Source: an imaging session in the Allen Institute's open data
# What visual cortex does between flashes, before and after a mouse quits

For half an hour, a mouse watched flashing stripes and licked when they turned. Then it stopped answering, and the stripes flashed on for another half hour. Its primary visual cortex (V1) identified their orientation almost perfectly in both halves. One of the clearest differences lay in the half second of blank screen between flashes.

While the mouse worked steadily, about 7% of the neurons became active in that gap, most of them after one particular pattern, and some behaved as if they saw its negative afterimage. After the mouse quit, this selective trace largely faded, and a rebound shared by most of the population more than doubled. The first few minutes looked much like the end, although the mouse was answering then, so the difference seems to follow the state of the cortex rather than performance. The session also shows that cells only 200 µm apart in depth differ sharply in how they treat repetition and brain state.

## The circuit and the experiment

Signals from the eye pass through the thalamus to layer 4 of V1, and from there up to layers 2 and 3, which project to other cortical areas. Many V1 neurons prefer edges of one orientation. Some also care about phase, meaning exactly where the light and dark bars fall.

This adult female mouse made a fast calcium indicator, jGCaMP8s, in both excitatory and inhibitory neurons, concentrated in their cell bodies. The recording follows 3,178 cells in a block of V1 400 µm wide, at eight depths from 44 to 314 µm, about 11 times a second. That span runs from layer 1 to roughly the top of layer 4. Activity is given as the percentage rise in a cell's fluorescence (ΔF/F) or as firing inferred from it.

The mouse was at an early stage of learning a change-detection task. A stationary grating appeared for 250 ms, followed by 500 ms of grey, and repeated at least ten times before turning by a right angle. Under this protocol a prompt lick after a turn earns water, and a premature lick postpones the turn. There were four gratings. Those at 0° and 180° share one orientation, and those at 90° and 270° share the other. I call the members of each pair twins and take them to be opposite in phase, with light and dark bars exchanged.

The mouse answered 71 of the first 86 changes, with a median delay of 330 ms, and none of the remaining 179. Below, "working" means the steady stretch from minute 10 to 26, picked after viewing the recording, when it answered 87% of changes and licked at 18% of comparable repeats. "After quitting" means the last 30 minutes. Running, pupil size and gaze were not available, so the only direct evidence of the animal's state is its licking.

## 1. The cortex rings after the mouse quits

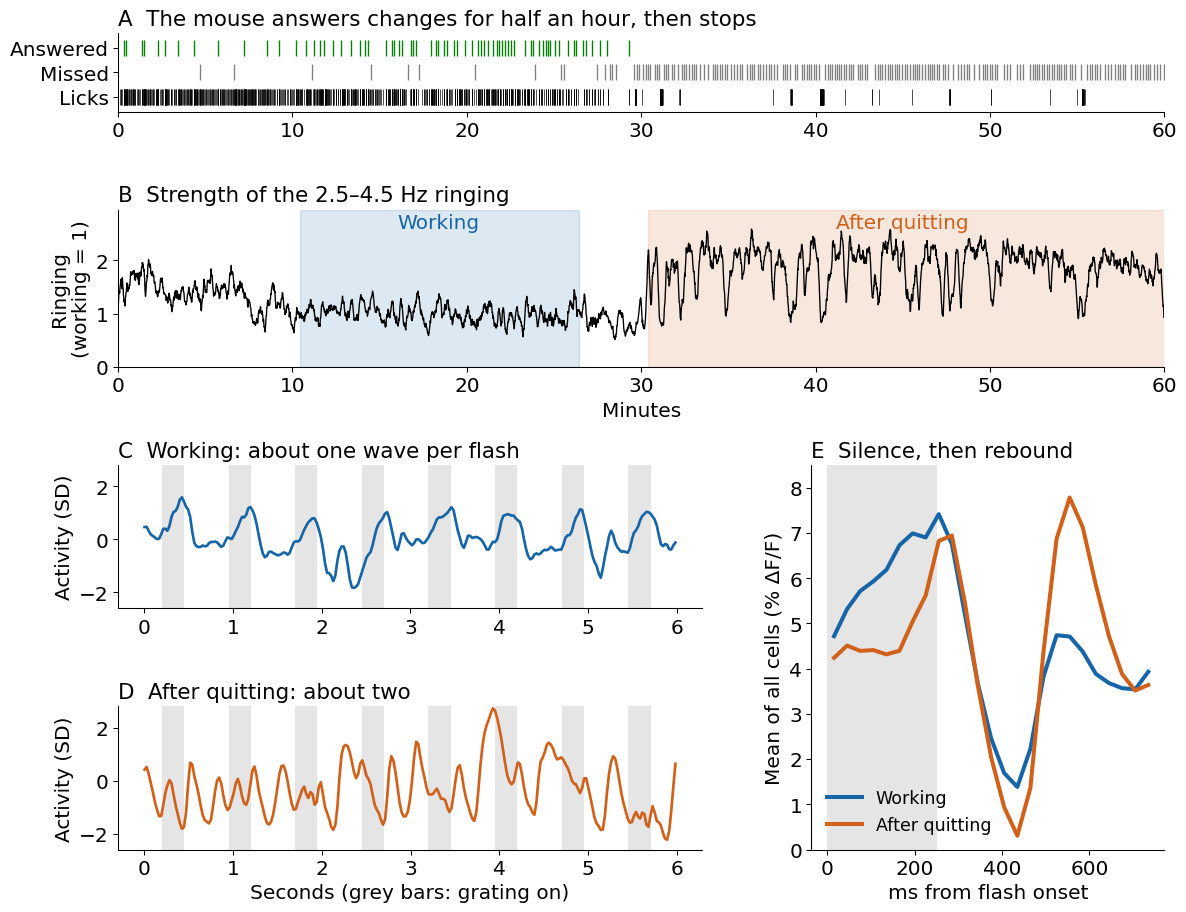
Flashes were followed by a lull. Mean activity reached its lowest point about 430 ms after flash onset, well into the grey, and then rebounded. While the mouse worked, the rebound was modest. After quitting it was 2.3 times as large, and its peak at 550 ms stood as high as the peak evoked by the grating itself (panel E). The population now produced 1.8 waves per flash instead of 1.2. Its fluctuations at 2.5 to 4.5 Hz, which I call ringing, grew 1.9-fold.

The rebound rose at all eight depths within about 25 ms. Averaged over flashes, it was significant in 72% of cells even after the entire glow of the surrounding tissue was discounted. Ringing was nearly absent on the grey screen before the task and began with the flashes. After quitting, about 60% of its power was locked to them, at two and three times the flash rate, so it was largely a driven response rather than a free-running rhythm.

Ringing was reversible within seconds. On the 14 occasions when the idle mouse licked again, sometimes only once, it fell to 62% of its usual late level (p < 0.001 against random moments). A fading indicator or drifting focus would not switch back and forth like this.

Ringing does not seem to be what made the mouse quit. Misses were already piling up while the cortex was calm, and sustained ringing began a minute after the last correct answer. The cortex also rang in the first seven minutes, at 1.5 times the working level, while the mouse answered 10 of 12 changes. It licked less selectively then, at 34% of repeats.

Other work has described visually evoked 3–5 Hz oscillations that reduce the responsiveness of mouse V1 neurons (Einstein et al., 2017), and has tied this rhythm to the loop between thalamus and cortex (Nestvogel and McCormick, 2022). The ringing here may be related: each flash could push that loop into inhibition, followed by a synchronous rebound. Low arousal may favour it but is unlikely to be the whole explanation. This cortex also rang while the mouse licked eagerly, and the first of those studies found its rhythm at both high and low arousal.

## 2. Some cells signal a grating after it has gone

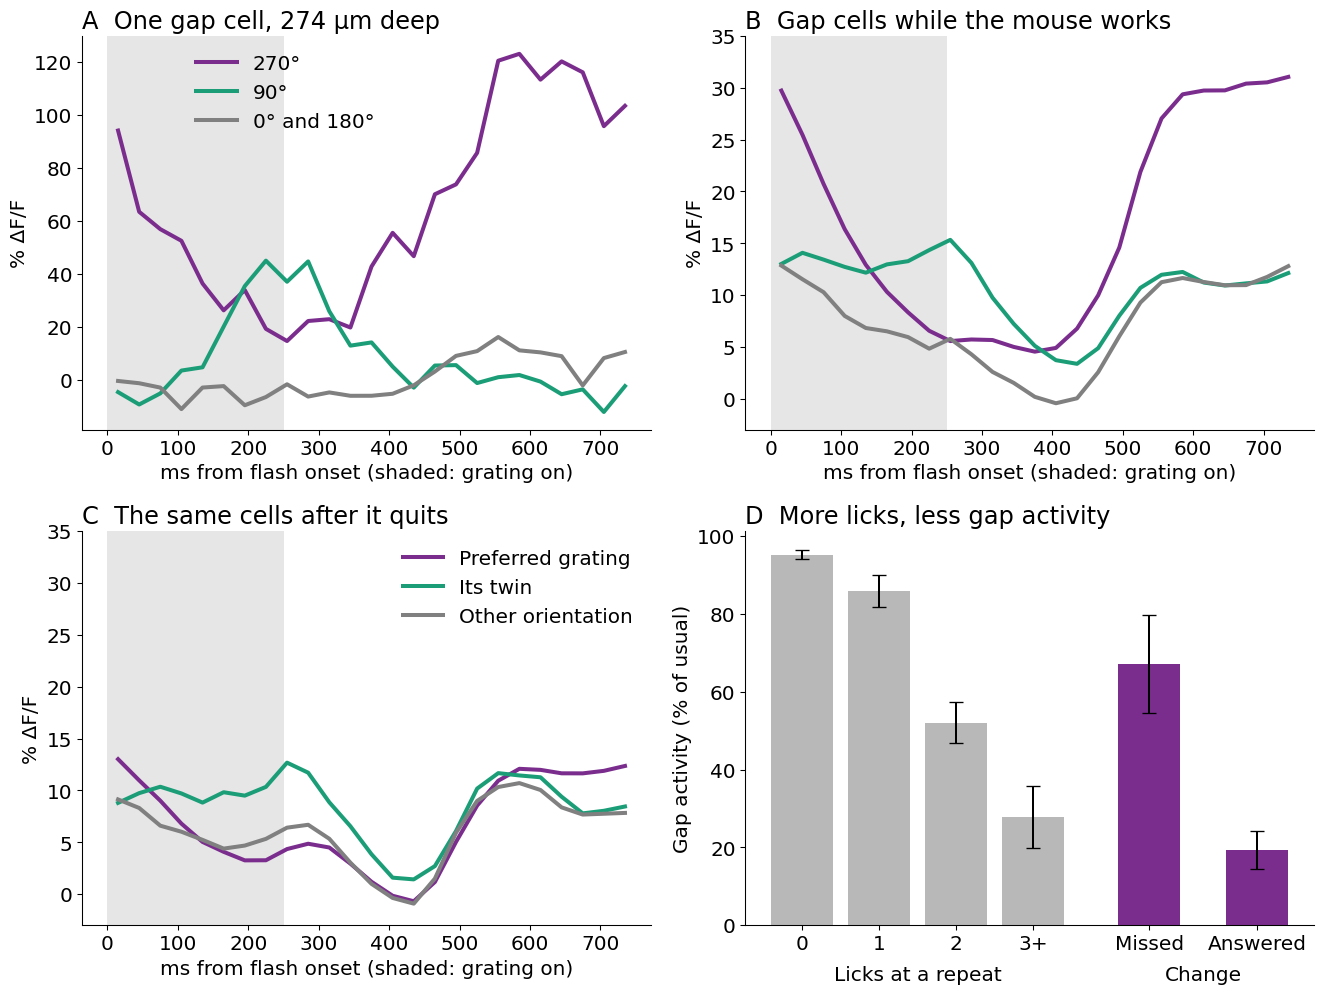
While the mouse worked, 909 cells (29%) reliably increased their activity during at least one grating. I call these flash cells. A largely separate set of 215 cells (7%) did the reverse: their activity fell during the flash and climbed in the grey. These gap cells rose most steeply about 250 ms after the grating vanished and stayed high until the next flash. No cell qualified when flash times were scrambled.

Of the gap cells, 84% distinguished among the gratings. On trials not used to choose them, the clearest gap cells reached 30% ΔF/F after their preferred grating and 11% after the others, including its twin (panel B). They therefore retained phase as well as orientation. Their preferences were uneven, with 111 of the 215 favouring the 270° grating.

The most extreme was a cell only 74 µm deep. It averaged 312% ΔF/F in the gap after the 90° grating and 2% after the 270° grating. It exceeded 100% in 95% of 280 gaps after the first, and in just 2 of 308 gaps after the second.

Forty-six gap cells were also flash cells, and they offer a clue to the mechanism. In 37 of them, the best grating during the flash was the twin of the best grating for the gap. The definitions all but rule out one grating being best for both, so chance would give about one in three. The cell in panel A is excited while the 90° grating is on the screen, and again after the 270° grating has left it. To such a cell, the grey that follows a pattern resembles that pattern with light and dark reversed.

One likely mechanism is the one behind negative afterimages. Inputs that respond to light and to dark adapt under the bars, and their balance tips the other way when the bars disappear. A slow response to the offset itself would look the same, because the return to grey brightens the dark bars and dims the light ones. Delayed, orientation-selective responses to flashed gratings are known in mouse V1 (Funayama et al., 2015). This session adds that the late activity can be specific to phase, and in some cells the phase is reversed.

The afterimage reading has limits. Across the whole population, phase preference in the gap was almost unrelated to phase preference during the flash (correlation −0.06). Among cells with a clear preference in both periods, only 44% reversed it, so V1 as a whole did not display a negative. Cells active only in the gap were also two to three times more active during the long grey periods at the session's ends than during the adjacent flashing, although unresponsive cells rose too. Part of their behaviour may be release from inhibition.

## 3. The trace in the gap is fragile

After quitting, the same gap cells reached only 12% ΔF/F after their preferred grating, against 9% after the others (panel C above). No new set of cells took over with comparable selectivity. The trace was weakened rather than erased: activity in the gap still identified which of the four gratings had been shown 75% of the time.

The gap signal suffered more than the response to the flash. For the 90° and 270° gratings, whose representation stayed stable through the hour, flash cells kept 64% of their margin for the preferred grating over the other orientation. Gap cells kept 27%. Their margin was 20 percentage points during work and about 3 during late ringing, and it recovered to 11.5 in the brief calm spells of the second half.

The margin was also only 4 points in the ringing first minutes, when the mouse was answering changes. The trace therefore followed cortical state more closely than it followed task performance, and the mouse could apparently answer with little of it.

Vigorous licking went with a break in the trace (panel D). In the gap after an answered change, the cells preferring the new grating reached just a fifth of their usual level (61 trials), against two-thirds after changes missed before the mouse quit (16 trials; p < 0.001). Mistaken licks at repeats, which earn no water, showed a graded effect. Gap activity was 86% of usual with one lick (103 trials), 52% with two (53 trials) and 28% with three or more (10 trials), close to the level after a correct answer.

The interruption therefore needs neither a reward nor a new grating. Nor was it confined to gap cells, since cells of neither class fired about 40% less in the gap after an answered change. A movement-related signal could cause it, as could a blink or change of posture that accompanies licking. After a correct answer, when licking went on longer, flash cells also gave about half their usual response to the next flash. Both groups had recovered by the flash after that.

## 4. Deep and shallow cells respond differently to state

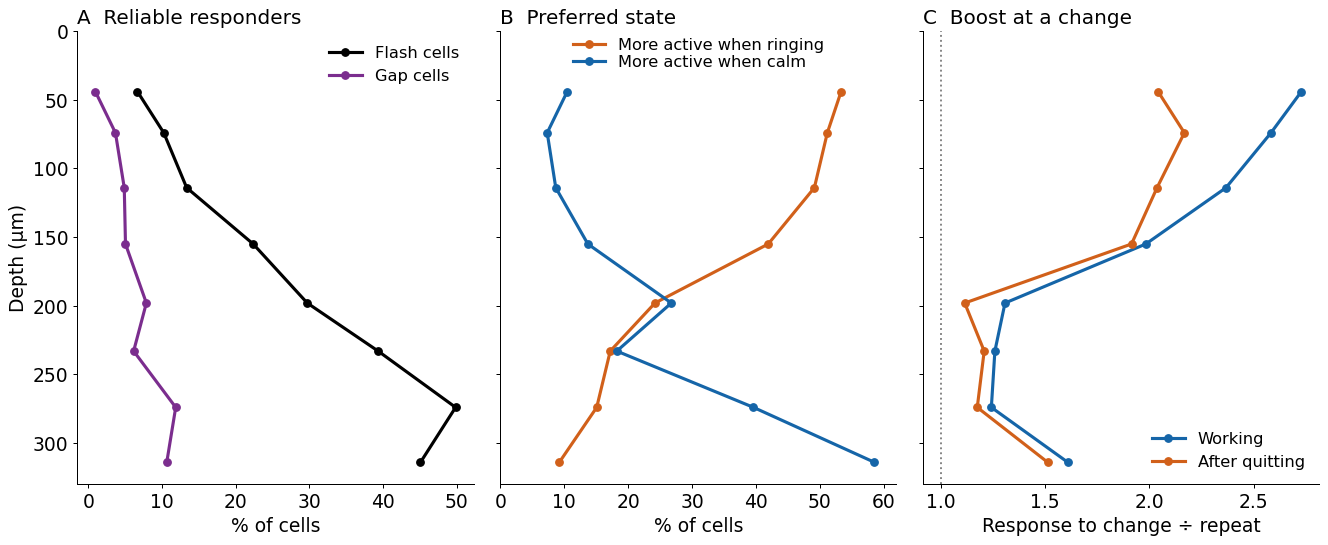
Flash cells became far more common with depth, from 10% of cells at 74 µm to 50% at 274 µm (panel A). Gap cells rose from 4% to 12%. The flash-cell gradient held among cells with similar measurement noise. A rise in responsiveness with depth has been reported before (O'Herron et al., 2020).

More surprising was how depth shaped the effect of state. In the second half, as the cortex alternated between ringing and short calm spells, 59% of the cells at 314 µm were more active when it was calm and 9% when it rang. At 114 µm and above the proportions were reversed, at 8% and 50%. The two tendencies crossed near 200 µm (panel B).

The effects were unequal in size. Inferred firing at 314 µm rose 2.2-fold in calm spells, whereas the three shallowest planes changed by about a tenth or less. Judged by firing rather than fluorescence, only 26% of the cells in those planes favoured ringing, against 12% that favoured calm. The two deepest planes became more active on all 14 late occasions of licking. Shallow and deep populations also drew apart: the correlation between their flash-to-flash fluctuations fell from 0.58 during work to 0.21 after quitting.

The reversal survived removal of the surrounding tissue's glow, and the focus drifted by no more than 1.5 µm over the hour. Brief movement of the brain cannot be fully excluded. The deep cells were also only slightly more active during steady work than after quitting, so the late calm spells may be bursts of arousal or running rather than returns to the working state.

My guess is that arousal strengthens thalamic drive to the deep cells, while added inhibition cancels that gain nearer the surface.

## 5. Shallow cells emphasise change, even when the mouse ignores it

The shallow cells responded weakly to a repeated grating but strongly to a new one. During work, cells at 155 µm and above fired 2.3 times as much to a changed grating as to a repeat of that grating (95% interval 2.1 to 2.5). For cells at 198 µm and below the factor was 1.3 (panel C above). The largest step lay between 155 and 198 µm, which is also where the microscope's two detectors divide the planes, so its sharpness is uncertain. The deepest plane rose again to 1.6, and in absolute terms its boost matched the shallow ones. These responses came in the first 230 ms, before nearly all licks, and the boost was essentially confined to the first flash.

After quitting, the factors were 2.0 and 1.25. The population's activity gave the correct new orientation on 171 of the 173 changes in those last 30 minutes, none of which the mouse answered. Earlier in the session, the shallow response did not differ detectably between answered changes and the 16 missed ones, and it showed no boost before mistaken licks.

This patch of V1 thus kept supplying the evidence that the task required, and the failure to act probably arose elsewhere. The likely source of the boost is adaptation: synapses used by the repeated grating weaken, and a new orientation arrives through rested ones. Models built on this principle reproduce neural responses and errors in the natural-image version of the task (Hu et al., 2021). Adaptation accumulating over successive synapses could explain the larger factor near the surface, though that was not tested here.

## 6. The code for phase is stable for only one orientation

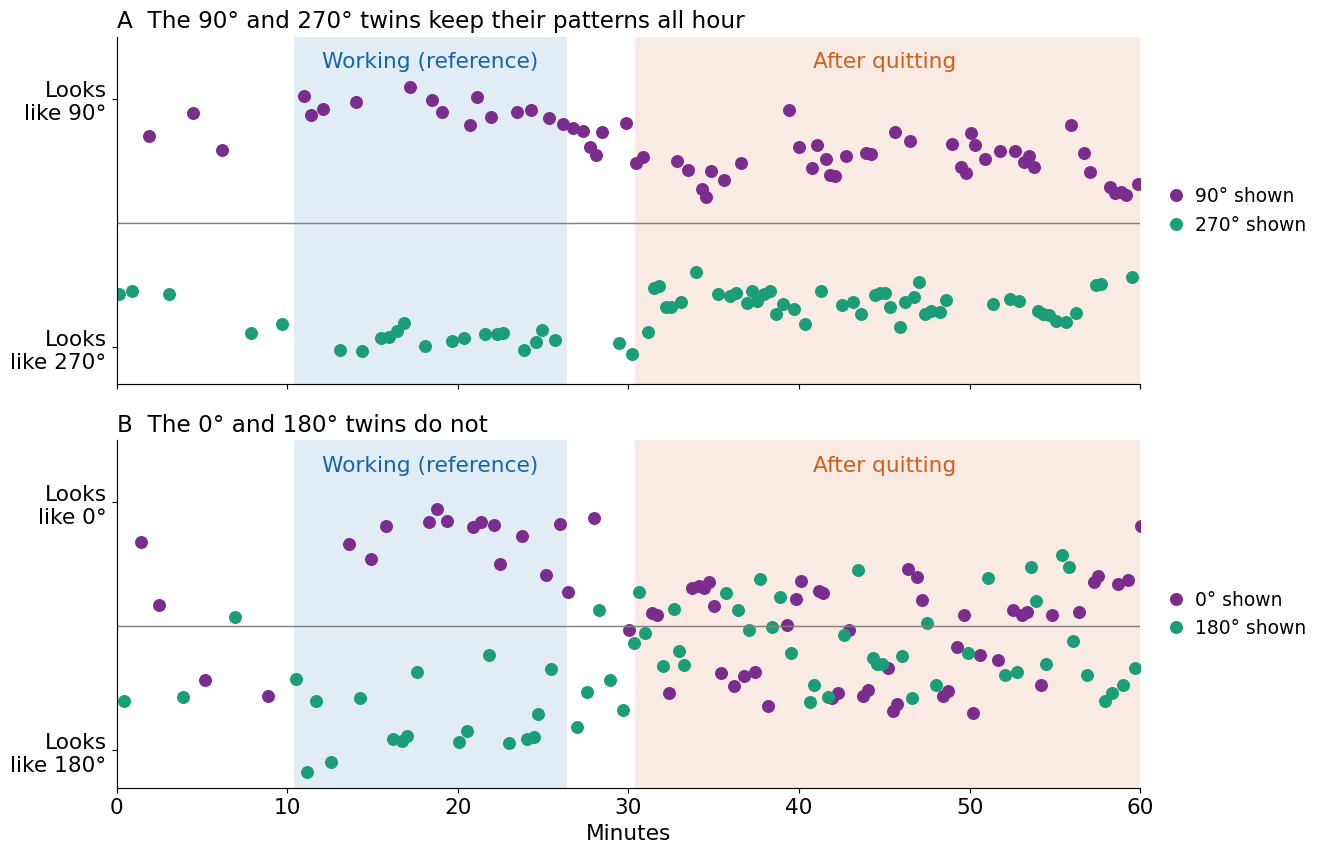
The task treats twins alike, but V1 did not. The median flash cell responded to the twin of its best grating with only 13% of its best response. In the figure, each dot is one run of repeated flashes, placed according to which twin's working-period pattern the population resembled.

The patterns for 90° and 270° lasted all hour. A readout based on the working period told them apart on 99.8% of flashes after quitting. The same approach for 0° and 180° scored 92% on held-out working trials but only 57% after quitting, close to chance. It also failed in the first ten minutes (46%), so the instability was not peculiar to quitting. Late in the session the cells still distinguished those twins, since a fresh readout scored 83%, but different cells now favoured each one. Orientation itself transferred between the halves at 99.8%.

A general loss of signal would have damaged both pairs. Shifts of gaze are a better explanation. Head-fixed mice move their eyes mainly horizontally (Meyer et al., 2020). Such a movement slides vertical bars across a cell's receptive field and leaves horizontal bars almost unchanged. If 0° and 180° were the vertical pair, as is conventional, the result follows without any rewiring. This remains an inference, because gaze was not available.

## 7. Cells act together by role as well as by distance

Apart from their responses to the gratings, cells shared little flash-to-flash variability during work, with a mean pairwise correlation of 0.021. Within a plane it fell from 0.049 for cells 10 to 25 µm apart to 0.023 at 200 to 300 µm. Discounting the entire glow of the surrounding tissue roughly halved these values but preserved the fall with distance.

Gap cells formed a loose group of their own. Those preferring the same grating correlated at 0.078, and even those preferring different gratings correlated at 0.050. Flash cells correlated at 0.051 when they shared a preference and 0.015 when they did not. Gap cells were no more tied to the flash cells for their own grating (0.027) than to other flash cells (0.025). This fits a separate input or a common gate for gap activity better than a simple handover from the cells that had just fired.

Orientation preferences were intermingled, as is usual in mice. Among strongly selective cells, neighbours within 50 µm agreed 52% of the time, the same as chance. One depth was an exception. At 233 µm, 73 of 97 strongly selective cells preferred the 0°/180° orientation, against 53% at other depths. The bias appeared in all four quarters of that plane but weakened after quitting. It might reflect a thin band of biased input, and it needs confirming in another animal.

## What this session suggests

In this one mouse, orientation and the signal for change were sturdy features of V1, surviving a complete halt in performance. Activity between flashes was much more dependent on state, ranging from a sparse trace of the last pattern to a rebound shared by most cells. The session cannot show whether training created the trace, whether the mouse used it, or whether the gap cells are excitatory or inhibitory. It does show that the grey interval is far from a neutral baseline: for some neurons, it was the most effective part of the stimulus.

